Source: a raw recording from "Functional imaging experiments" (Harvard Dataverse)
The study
Two-photon imaging of one mushroom body output neuron type per fly (MBON03, MBON04 or MBON22) in 27 tethered Drosophila, each recorded in five 5-minute trials: alone, before, during, and 1 h and 2 h after a second fly enters the arena. Housing is inferred from file labels.

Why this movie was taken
It is this fly's first trial, the control, 10 min after mounting, with no second fly and no timed stimulus. The adult female is head-fixed on an air-supported ball; "gro" is taken to mean group-housed. MBON22 (MBON-calyx) neurites express GCaMP6s and tdTomato. Three panels show one field: top, GCaMP6s (green, calcium); middle, GCaMP6s dF/F, black (0 or less) to pale yellow (1 or more), F0 being each pixel's 20th percentile, with dim pixels damped; bottom, tdTomato (magenta, calcium-insensitive). Single plane, 0.386 µm/pixel, orientation unknown. 300 frames, 1.00 s apart, each the mean of 8 raw frames, rigidly aligned on tdTomato and smoothed; edges exposed by alignment are filled by reflection. Contrast is set per movie. Focal drift, deformation and bleaching are uncorrected, so changes shared with tdTomato may not be calcium. The authors excluded the first minute because laser onset appeared to affect fluorescence. Walking is not shown. The recording was not chosen for its content and may be uneventful.

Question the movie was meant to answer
What is the calcium activity of MBON22 neurites while the fly is alone, and does it vary over time or between parts of the field?

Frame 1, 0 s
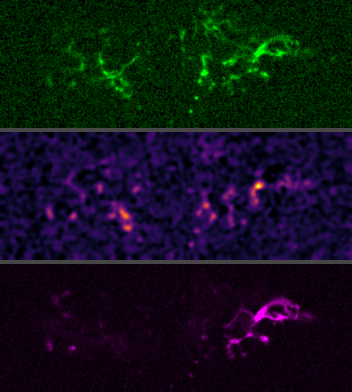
MBON22 is an output neuron of the mushroom body, one per hemisphere. Other work places its dendrites in the calyx, the pedunculus and the lateral horn, and its axon terminals in the crepine on both sides of the brain (PMC4273437). It can therefore sample Kenyon cells where they receive olfactory and other sensory input, and pass the result outside the mushroom body; which of these regions this field shows is unknown. Spikes and synaptic drive admit calcium, which brightens GCaMP6s over a fraction of a second and fades over about a second or more; tdTomato reports only where the neurites lie and how well they are in focus. With no companion fly or timed stimulus, this trial probes ongoing activity, probably shaped by internal state and the fly's own movement.

At the start, calcium looks uneven across the neurites. One branched arbor and scattered varicosities stand above their own baseline, as does the base of a thick, looping neurite, where dF/F is highest, while much of the loop itself sits near or below baseline. That loop is the strongest tdTomato structure, and the high base beside a low loop could come from a small shift of the tissue rather than local calcium. The opposite arbor is bright in GCaMP6s but faint in tdTomato, so structure is harder to check there. The signal outside the neurites is raised too in this first second, which points to laser onset, so none of this can yet be called spontaneous activity.

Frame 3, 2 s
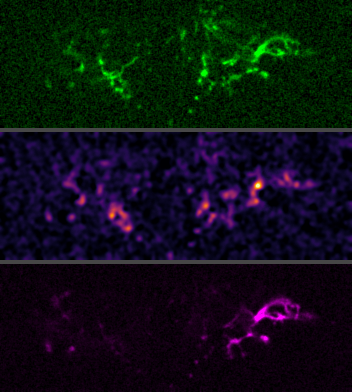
The brain most likely moved for about a second and then settled back, and this explains most of what changes in MBON22 here. At 1 s the forked branch of the arbor across from the loop largely disappeared and a compact cluster of its twigs stood out instead, with dF/F reaching the top of the scale there beside patches below baseline. Two outlying varicosities peaked at the same moment, and they also brightened in tdTomato, which calcium cannot do. By 2 s the fork was back and the varicosities had dimmed. Neurites do not remodel and recover this fast, so tissue probably slid through the focal plane, perhaps because the fly moved its legs or proboscis or pumped hemolymph; its behaviour is not shown.

Once the tissue has settled, the neurites are not quite as they were. At 2 s the loop and the branch below it are roughly 10 to 20% brighter in GCaMP6s than at 0 s, while their tdTomato is nearly the same, and the opposite arbor rises similarly. That fits a modest calcium rise beginning in the first seconds, but the laser has only just come on and could itself have caused it. The loop's base and the twig cluster still sit above baseline, which could be calcium, residual displacement or the laser-onset effect.

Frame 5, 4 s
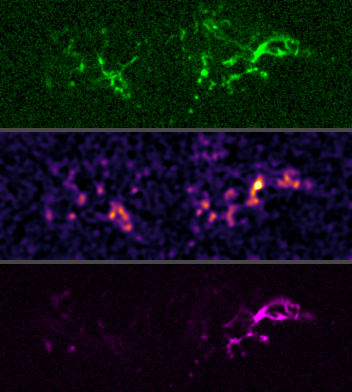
MBON22's calcium probably creeps up over these two seconds, most clearly in the branch below the loop. That branch gains about 15% in GCaMP6s from 2 to 4 s while its tdTomato stays level, and the thin process between the upper tuft and the loop's base gains about as much with tdTomato also steady. Growing brightness without a matching structural change is what added calcium would do. The loop's base stays the highest above baseline and its high patch widens slightly, while tdTomato shows the base almost unchanged. The tissue is therefore steadier than at 1 s, but a lasting offset from its usual position could still raise dF/F along one edge of so bright a neurite.

The upper tuft stays bright across the interval, and the twig cluster across the field flickers without a trend. The largest varicosity between the two arbors rises a little at 3 s and falls by 4 s, no more than the frame-to-frame variation. A slow, modest rise would fit drive from Kenyon cells, but a response to the onset of laser scanning is at least as likely this early.

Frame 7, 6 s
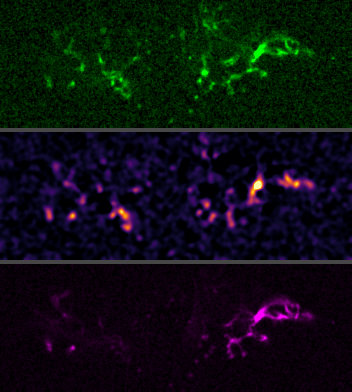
MBON22's early calcium rise seems to peak near 5 s and then ease, at the same moment as the brain shifts again. At 5 s the branch below the loop is at its brightest so far, about 40% brighter in GCaMP6s than at 0 s although its tdTomato is no stronger, which movement alone does not explain. Between 5 and 6 s the tissue then moves in the same way as at 1 s but less far: the forked branch opposite the loop fades into a row of twigs, and the two outlying varicosities brighten in both GCaMP6s and tdTomato. That pairing, now seen twice, points to the plane moving between neighbouring depths of the arbor, as a repeated body or hemolymph movement could cause; which one is unknown.

The upper tuft, the thin process and the lower branch dim at 6 s in both signals, so part of their fall is lost focus; the tuft loses somewhat more GCaMP6s than tdTomato, so some calcium may be falling too. The loop's base stays at the top of the dF/F scale throughout, so its elevation does not depend on this movement alone, although a saturated scale could hide changes. The rise and its easing could be ongoing activity or a laser-onset effect.

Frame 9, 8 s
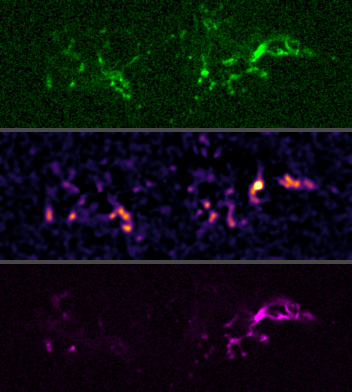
MBON22's early calcium rise appears to be subsiding, while the brain stays in the position it took up at 6 s. The shift at 1 s reversed within a second, but here the two outlying varicosities stay bright in both GCaMP6s and tdTomato through 8 s, and the forked branch does not return. A sustained change in posture or internal pressure, or slow focal drift, would therefore fit better than another brief twitch.

Within this steadier view, the branch below the loop loses about 11% of its GCaMP6s from 6 to 8 s against about 4% of its tdTomato, and the upper tuft also dims more in GCaMP6s than in tdTomato. Falling calcium over two to three seconds, a plausible pace for GCaMP6s, would do this, and it returns these neurites to about their usual level for this depth. Whether the rise and fall were activity or a laser-onset effect cannot be told apart. The loop's base, its far end and the twig cluster stay above baseline. Because focus has changed relative to the earlier frames, that persistence alone does not establish tonic activity.

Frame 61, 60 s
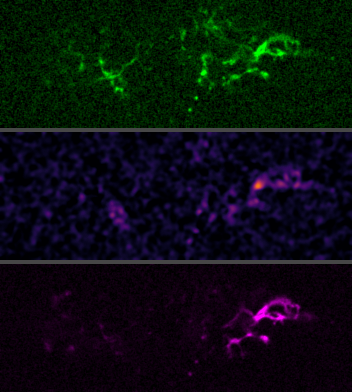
The brain drifts slowly and is also jolted back toward its old position, so most of the change since 8 s reflects where the imaging plane cuts MBON22, not its calcium. Until about 28 s the neurites stay close to their 8 s appearance. From then on tdTomato in the outlying varicosities and the loop's base declines in steps, so the drift I suggested at 8 s was at least part of the story. Brief reversals ride on it, near 37, 41, 48 and 54 s: at 54 s the fork broke up and both varicosities were bright in tdTomato, as at 8 s, before recovering over the next two seconds. By 60 s the fork and thin process are back and the varicosities are faint in both signals.

The loop's base also needs correcting: its elevation follows tdTomato closely, saturating at 54 s, falling to about a third of that at 52 s and moderate now, so it is poor evidence for tonic calcium. Allowing for position, GCaMP6s rose once more across the neurites for a second or two near 11 s, by roughly 10 to 20%, and otherwise stayed close to its usual level. That small rise falls in the first minute, when laser onset may still matter.

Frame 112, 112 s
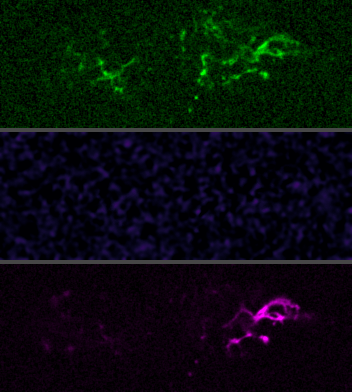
MBON22 sits near its calcium baseline at 112 s, with dF/F close to zero in both arbors and along the loop. Compared with 60 s, GCaMP6s is dimmer through the loop and the branch below it, while tdTomato keeps the loop's shape and apparent brightness. The lower branch has lost its hooked twigs in tdTomato, so depth differs, but the loop and lower branch are also about 15% dimmer in GCaMP6s than at other moments when the tissue lay at the same depth. The opposite arbor, upper tuft and varicosities are within about 5% of their usual level. A modest, local fall in calcium is therefore likely. The same two neurites had run slightly high, by roughly 5 to 15%, around 70 to 79 s, so they seem to fluctuate together, apart from the rest.

The strongest elevations still change together with position. From 105 to 107 s, the outer loop and the bulb ending the lower branch rise weakly; from 108 to 111 s, the loop's base and opposite twig cluster stand out instead, then fade by 112 s, and tdTomato follows the same switch. Such alternation probably reflects tissue movement, with the smaller calcium changes hidden beneath it. The quiet frame also argues against a continuously high signal, although baseline dF/F does not mean that MBON22 is silent.

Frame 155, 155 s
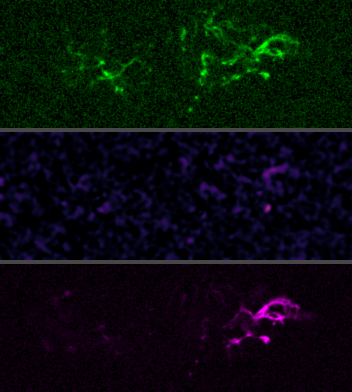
MBON22 shows no clear lasting change in calcium since 112 s, and its neurites pass through a slow, repeating displacement. From 147 to 149 s dF/F rises weakly around the upper tuft, the arc of the loop and the bulb ending the lower branch. It moves to the loop's base and the opposite twig cluster from 150 to 152 s, nearly vanishes by 154 s, and returns to the arc and bulb at 155 s. Faint tdTomato spots in the opposite arbor fade again by 154 to 155 s, so movement is likelier than a calcium wave for this sequence. It repeats the order seen from 105 to 112 s, and the displacement recurs about every 8 s through this interval. Slow hemolymph pumping or body movement could set that rhythm, but its source is unseen. The fork stays intact throughout, so these excursions are smaller than the one at 54 s.

A separate, briefer change is not explained by position. Near 144 to 145 s the loop and lower branch lose about a quarter or more of their GCaMP6s for one or two seconds while tdTomato there stays level, and they recover by 147 s. The opposite arbor barely changes. A short fall in calcium confined to these two neurites is the likeliest reading; a pause in their drive could cause it, but the frames do not show one.

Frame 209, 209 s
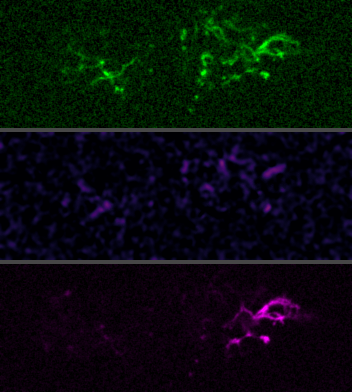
MBON22 shows no clear lasting change in calcium since 155 s, and both arbors keep their structure and similar GCaMP6s and tdTomato brightness. The neurites still switch between two states. From 201 to 205 s, dF/F is raised in the upper tuft, the thin process, the loop's arc and the lower branch's bulb. At 206 s these sites fall together while the opposite twig cluster rises, and spots in that arbor and the outlying varicosities strengthen in tdTomato. By 209 s the first pattern returns weakly and those tdTomato spots fade, so tissue displacement remains the likeliest cause. The near-baseline frame at 207 s, between two frames of twig-cluster elevation, shows that single cycles are uneven, but the displacement still recurs about every 8 to 9 s across this interval.

The raised phase is stronger in the tuft than at 147 to 149 s and lasts several seconds, so a little added calcium is possible. Its collapse within one frame, however, is fast for GCaMP6s decay. A clearer calcium change comes earlier: from about 189 to 192 s the loop and lower branch sit nearly 20% below their usual GCaMP6s for that depth, with tdTomato normal, and recover by 194 s. The opposite arbor and tuft change much less, so these two neurites again vary on their own.

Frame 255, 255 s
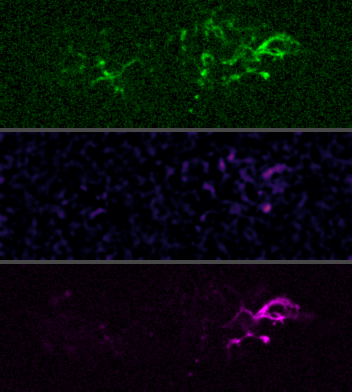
MBON22's calcium now differs between two sets of its neurites, which move in opposite directions. From about 250 to 255 s the opposite arbor, the upper tuft and the varicosities between the arbors all dim together, to about 16% below their usual GCaMP6s for that depth, while their tdTomato changes by only a few percent. Over the same seconds the loop and the branch below it hold their level or rise slightly, and the bulb stands above baseline. Those two had run about 12% low from 212 to 238 s, lowest near 227 s, and climbed back by about 240 s. A tilt or depth drift should have altered tdTomato too, so a real fall in one set and recovery in the other is likelier. The two sets could be different compartments of one neuron, such as dendrite and axon, or neurites of the two MBON22 cells; the field does not say which. By 255 s the dimmed set is starting to recover.

The slow displacement continues beneath this. At 247 s the loop's base and twig cluster are raised together, with tdTomato spots in the opposite arbor, as in earlier excursions. These have come 6 to 10 s apart since 208 s, so the rhythm of about 8 s persists but is uneven, and no further excursion has come by 255 s.

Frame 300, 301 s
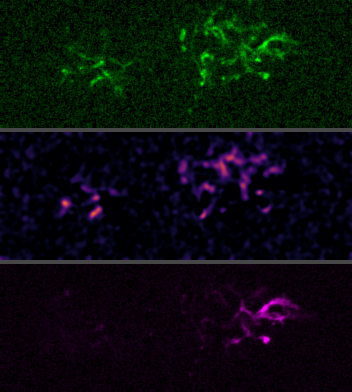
MBON22's calcium rises across all its visible neurites late in the trial, the clearest activity so far. The loop and the branch below it brighten first, by about 20% near 260 s. Then, within about two seconds of 271 s, the opposite arbor, upper tuft and varicosities rise together with them. From 272 to 281 s the loop and lower branch are about 30% above their usual GCaMP6s for the same depth and the other neurites about 10 to 20% above, while tdTomato is unchanged to within about 2%. A rise that follows whole neurites and lasts many seconds suggests sustained shared input or spiking. It begins just after a tissue displacement at 270 s, so a movement of the fly could be linked to it; walking is not shown.

The decline differs by region. The loop and lower branch ease after about 287 s and end slightly below their usual level, whereas the tuft and varicosities remain about 10% high at 301 s and the opposite arbor a little less. Depth changes overlie this end: near 282 s, at 287 to 290 s and from about 296 s the fork breaks into separate twigs, the outlying varicosities are faint, and tdTomato thins in the loop and lower branch while revealing a process between them. Earlier large shifts brightened those varicosities and dimmed the tuft, so the tissue probably moved the opposite way.

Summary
MBON22 is thought to collect Kenyon cell output in the calyx and neighbouring input regions and carry it to the crepine on both sides (PMC4273437); GCaMP6s follows its calcium and tdTomato its position. The largest changes in the movie are neurites moving through the imaging plane. The loop's base stays far above baseline until about 30 s, weakens in steps to about 90 s, then returns only in brief pulses, and tdTomato there follows the same course. The opposite arbor's outlying varicosities fade in tdTomato too (bright at 0 and 6 s, faint at 60 s, nearly gone by 209 s). Slow depth drift therefore ran through the trial, with a displacement about every 8 s superimposed.

Beneath this, calcium also changes. Compared with moments at the same depth, GCaMP6s rises modestly over the first 5 s, probably a laser-onset effect, since two later trials of this fly also brighten over their first 10 to 15 s with tdTomato steady. The clearest event is a rise in every visible neurite from about 271 s, about 30% in the loop and lower branch and 10 to 20% elsewhere, with tdTomato unchanged. It lasts 15 s or more, longest in the upper tuft, whose late gain is therefore mainly calcium, not drift.

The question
Yes, though the changes are modest. While the fly is alone, MBON22's calcium varies over time, by roughly 10 to 30% once position is allowed for. Quiet frames, as at 112 and 154 s, limit large activity but do not show silence, since F0 comes from the same trial. The sharpest dF/F differences (1, 6, 54 and 206 s) are displacements, as tdTomato or the visible branches show.

Calcium also varies between parts of the field. The loop and lower branch fluctuate almost as one (correlation about 0.9 from 60 to 240 s), and the opposite arbor, upper tuft and central varicosities form a second set (0.6 to 0.7), with little relation between the two (0.1 to 0.2). Around 250 to 255 s the second set falls about 16% while the first does not, and from 271 s both rise together. This is one fly in a single plane, and position is only approximately corrected, so small differences should be read with caution.

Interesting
1. The brain is displaced about every 8 s, clearly from 60 to 250 s though with uneven single cycles. Proboscis, leg, gut or hemolymph movements could pull it. I am confident of displacement, not of its source. Filming the fly during fast volumetric imaging would test this.

2. The rise from 271 s could be spontaneous, Kenyon cell-driven activity or a response to the fly's movement, since it starts just after a displacement. I am fairly confident that it is calcium, much less so of its cause. Walking records and Kenyon cell silencing, with volumetric imaging, would separate these.

3. The opposite arbor and upper tuft are bright in GCaMP6s but faint in tdTomato, while the loop is strong in both, and the same division separates the two sets that vary independently. They could belong to the two MBON22 cells, each of which sends terminals to both sides, or be dendrite and axon of one cell; resting calcium or unequal reporter expression could add to the contrast. A z-stack tracing each neurite, or labelling a single MBON22, would distinguish them.

